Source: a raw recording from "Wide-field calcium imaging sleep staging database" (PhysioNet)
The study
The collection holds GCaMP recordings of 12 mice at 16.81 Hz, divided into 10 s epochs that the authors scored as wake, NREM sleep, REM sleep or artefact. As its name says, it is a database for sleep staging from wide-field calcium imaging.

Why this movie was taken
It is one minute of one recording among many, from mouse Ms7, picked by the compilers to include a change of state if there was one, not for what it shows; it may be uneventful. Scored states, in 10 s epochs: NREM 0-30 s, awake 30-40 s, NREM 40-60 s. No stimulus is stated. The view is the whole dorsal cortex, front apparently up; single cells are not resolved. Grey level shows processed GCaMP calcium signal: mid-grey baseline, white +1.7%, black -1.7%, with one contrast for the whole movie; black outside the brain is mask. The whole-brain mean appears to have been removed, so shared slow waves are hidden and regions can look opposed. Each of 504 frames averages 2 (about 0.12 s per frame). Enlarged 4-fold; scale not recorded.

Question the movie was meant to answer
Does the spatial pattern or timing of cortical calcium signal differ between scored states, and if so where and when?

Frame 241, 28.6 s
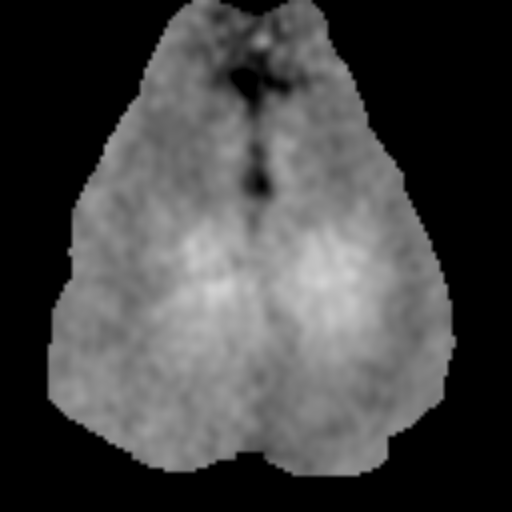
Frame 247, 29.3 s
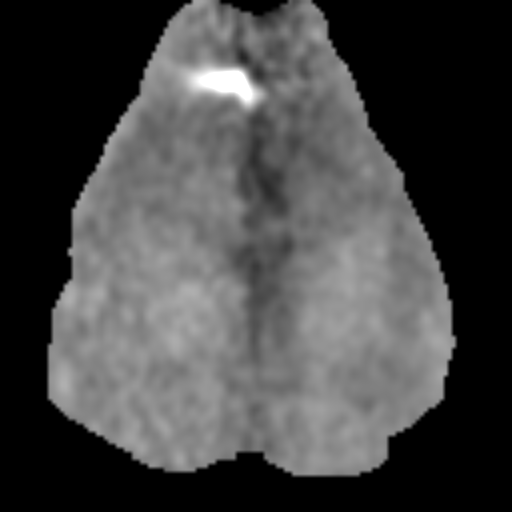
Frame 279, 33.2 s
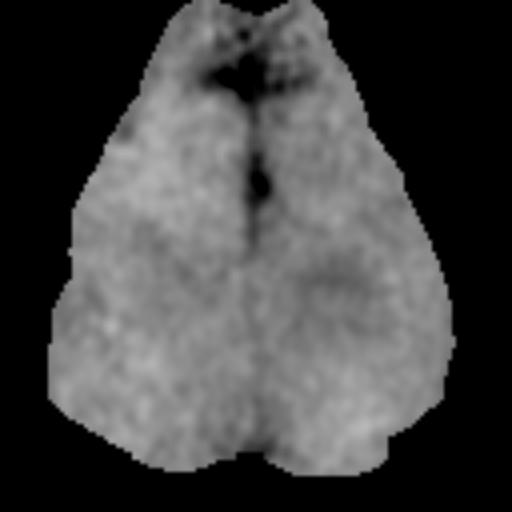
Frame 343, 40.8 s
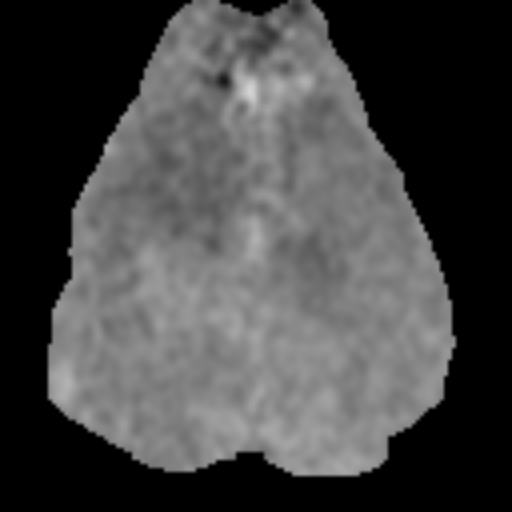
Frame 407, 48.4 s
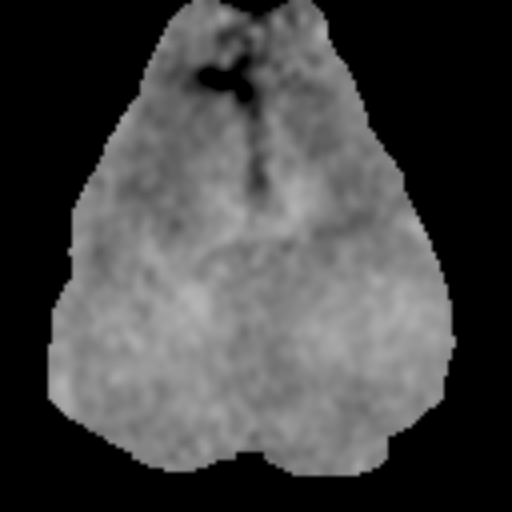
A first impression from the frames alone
A NREM-like rise and paired dip occur inside the scored wake epoch while the vessels are almost neutral. The cortex is nearly flat at 34.3-36 s. It then makes a matched posterior rise (36.6 s) and a matched medial parietal dip (37.5-37.9 s) whose map resembles the NREM deficits at 27.2 and 51.3 s. At 37.6 s the frontal vein and sinus are close to baseline, so this is one of the dips least open to a vascular explanation. Inference: the mouse may have been fully awake only in the first half of the epoch and already dozing, or wake may contain local slow-wave-like events. Either would blur the state comparison, because one 10 s label would cover two regimes.

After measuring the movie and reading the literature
Same cortical pattern in sleep and brief wake
During one ten-second stretch scored as awake between sleep stretches, this mouse's cortex kept showing the same two-sided back-of-brain rises and dips as in the neighbouring sleep, and because such events are also common in another mouse's wake they do not show that the mouse had dozed off.

In this minute the mouse sleeps, is scored awake for 10 s, then sleeps again. The first reader saw a NREM-like rise and dip late in the wake epoch, with near-neutral vessels, and proposed late dozing or local slow-wave-like events in wake. The deciding tests, EEG, EMG and the restored mean, cannot be run on this record.

The event is there. Parietal cortex on both sides rises at 36.6 s (right +0.58%, left +0.45% at peak) and dips at 37.5-38.1 s (right to -0.37%, left to -0.28%). Against a template from NREM frames only, r is 0.90 and -0.90; none of 1,600 random smooth maps exceeded 0.76.

Three parts of the finding fail. Vessels are strongly dark at the rise (-1.46%, -1.35%), and vessel regression cuts it from 0.128 to 0.049, though the dip holds. The rise-dip pairing is matched by 46% of phase-randomised traces. The epoch is not two regimes: the map appears at 30.2 and 33.9 s, and its halves differ less than those of 91% of NREM windows.

What remains is a recurring bilateral front-back pattern. In the one wake epoch its shape matches NREM at 0.96, as do NREM epochs left out of the template (0.84-0.96), with 4 rises against 2-7. Raw amplitude is lowest in wake (0.058 vs 0.065-0.101), but after vessel regression wake falls within the NREM range (0.050 vs 0.046-0.080), so no amplitude difference is claimed.

The pattern is not a reliable sign of NREM. Ms6 shows 7 rises in 3 wake epochs and 9 in 3 NREM epochs, though its two later NREM epochs are stronger. Three other Ms7 movies rarely show it: 4 rises in 9 wake epochs, 1 in 5 NREM.

Processing could contribute. Mean removal makes regions look opposed and can turn a global wave into a front-back pattern with dark vessels; blood could do so too. This affects the rise most. The minute was chosen for its state change, so it is not a random sample.

The nearest paper, from the same laboratory, reports front-back delta structure after global regression under anaesthesia, lost in wake (PMC5648115). Slow waves in resting wake are known (PMC5401891), and head-fixed mice change state often (PMC7758068). The source paper was not found (a check is the record).

Verdict: a real but ordinary event; drowsiness is neither shown nor excluded.

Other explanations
1. Awake in the first half, dozing in the second (first reader): about 5%. Against: same map at 30.2 and 33.9 s, halves alike. For: the 36.7 s rise is the largest of the epoch. 
2. Whole epoch drowsy or mixed: about 40%; a way of reading the best explanation, not an alternative to it. For: NREM on both sides, same map; head-fixed mice change state often (PMC7758068). Against: scored wake by the authors; map not specific to sleep in Ms6. Needs EEG/EMG, not available. 
3. Quiet-wake fluctuations not specific to sleep: about 40%; likewise a reading of the best explanation. For: Ms6, 7 wake and 9 NREM rises. Against: other Ms7 wake epochs show few (4 in 9). 
4. Vascular signal or mean removal makes much of the pattern: about 20-25% for the rise, about 10% for the dip. For: rise falls about 60% on regression. Against: dip survives; the wake component still matches the NREM template after regression (r=0.94). Regression may remove true shared neural signal. 
5. Noise: under 5% for the map (0 of 1,600 random fields reach 0.90); but the rise-then-dip timing is no more than expected by chance (46%). 
Percentages are judgements.

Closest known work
Nearest: PMC5648115 (Wright et al. 2017, Culver laboratory; opened, passages read): widefield GCaMP6 with global signal regression; at 0.4-4 Hz under ketamine/xylazine a front-back correlated/anti-correlated structure, with somatomotor regions leading and visuoparietal lagging; reported lost in awake mice. Same: method, band, front-back opposition. Differs: anaesthesia and group connectivity, not single events in scored sleep. Left as new: only that one scored wake epoch keeps a front-back pattern matching its NREM neighbours. 
PMC5401891 (Shimaoka et al. 2017; opened, passages read): slow-wave motifs conserved from anaesthesia toward awakening; cites slow waves in resting wakefulness. Differs: voltage indicator, anaesthesia. 
PMC7758068 (Turner et al. 2020; opened, passages read): head-fixed mice change state often, scored at 5 s; in only about 50% of 10-15 s rests were mice awake throughout. Differs: no such maps. 
Not opened (search results only): PMC12632314, PMC4686423, PMC10015011.

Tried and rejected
Unfiltered template projection on other movies: dominated by slow drift, replaced by 0.3-2 Hz. One amplitude threshold for all movies: unfair, replaced by each movie's own SD. Weaker in wake with fewer dips: did not survive vessel regression. Rise-dip pairing: no more than chance. Early/late wake: null. Ms6 alignment: shifting the template by up to 4 px vertically and 3 px sideways leaves 5-8 wake and 6-12 NREM rises, so the rise is somewhat commoner in NREM in most alignments but wake is never empty; after vessel regression 8 wake, 8 NREM. Ms6 amplitude is higher in its last two NREM epochs (0.072, 0.079 vs wake 0.038-0.059), which does favour a partial NREM link in that mouse. Ms1_fc5: only band SD measured. Not possible here: EEG/EMG, restoring the mean, many wake epochs.

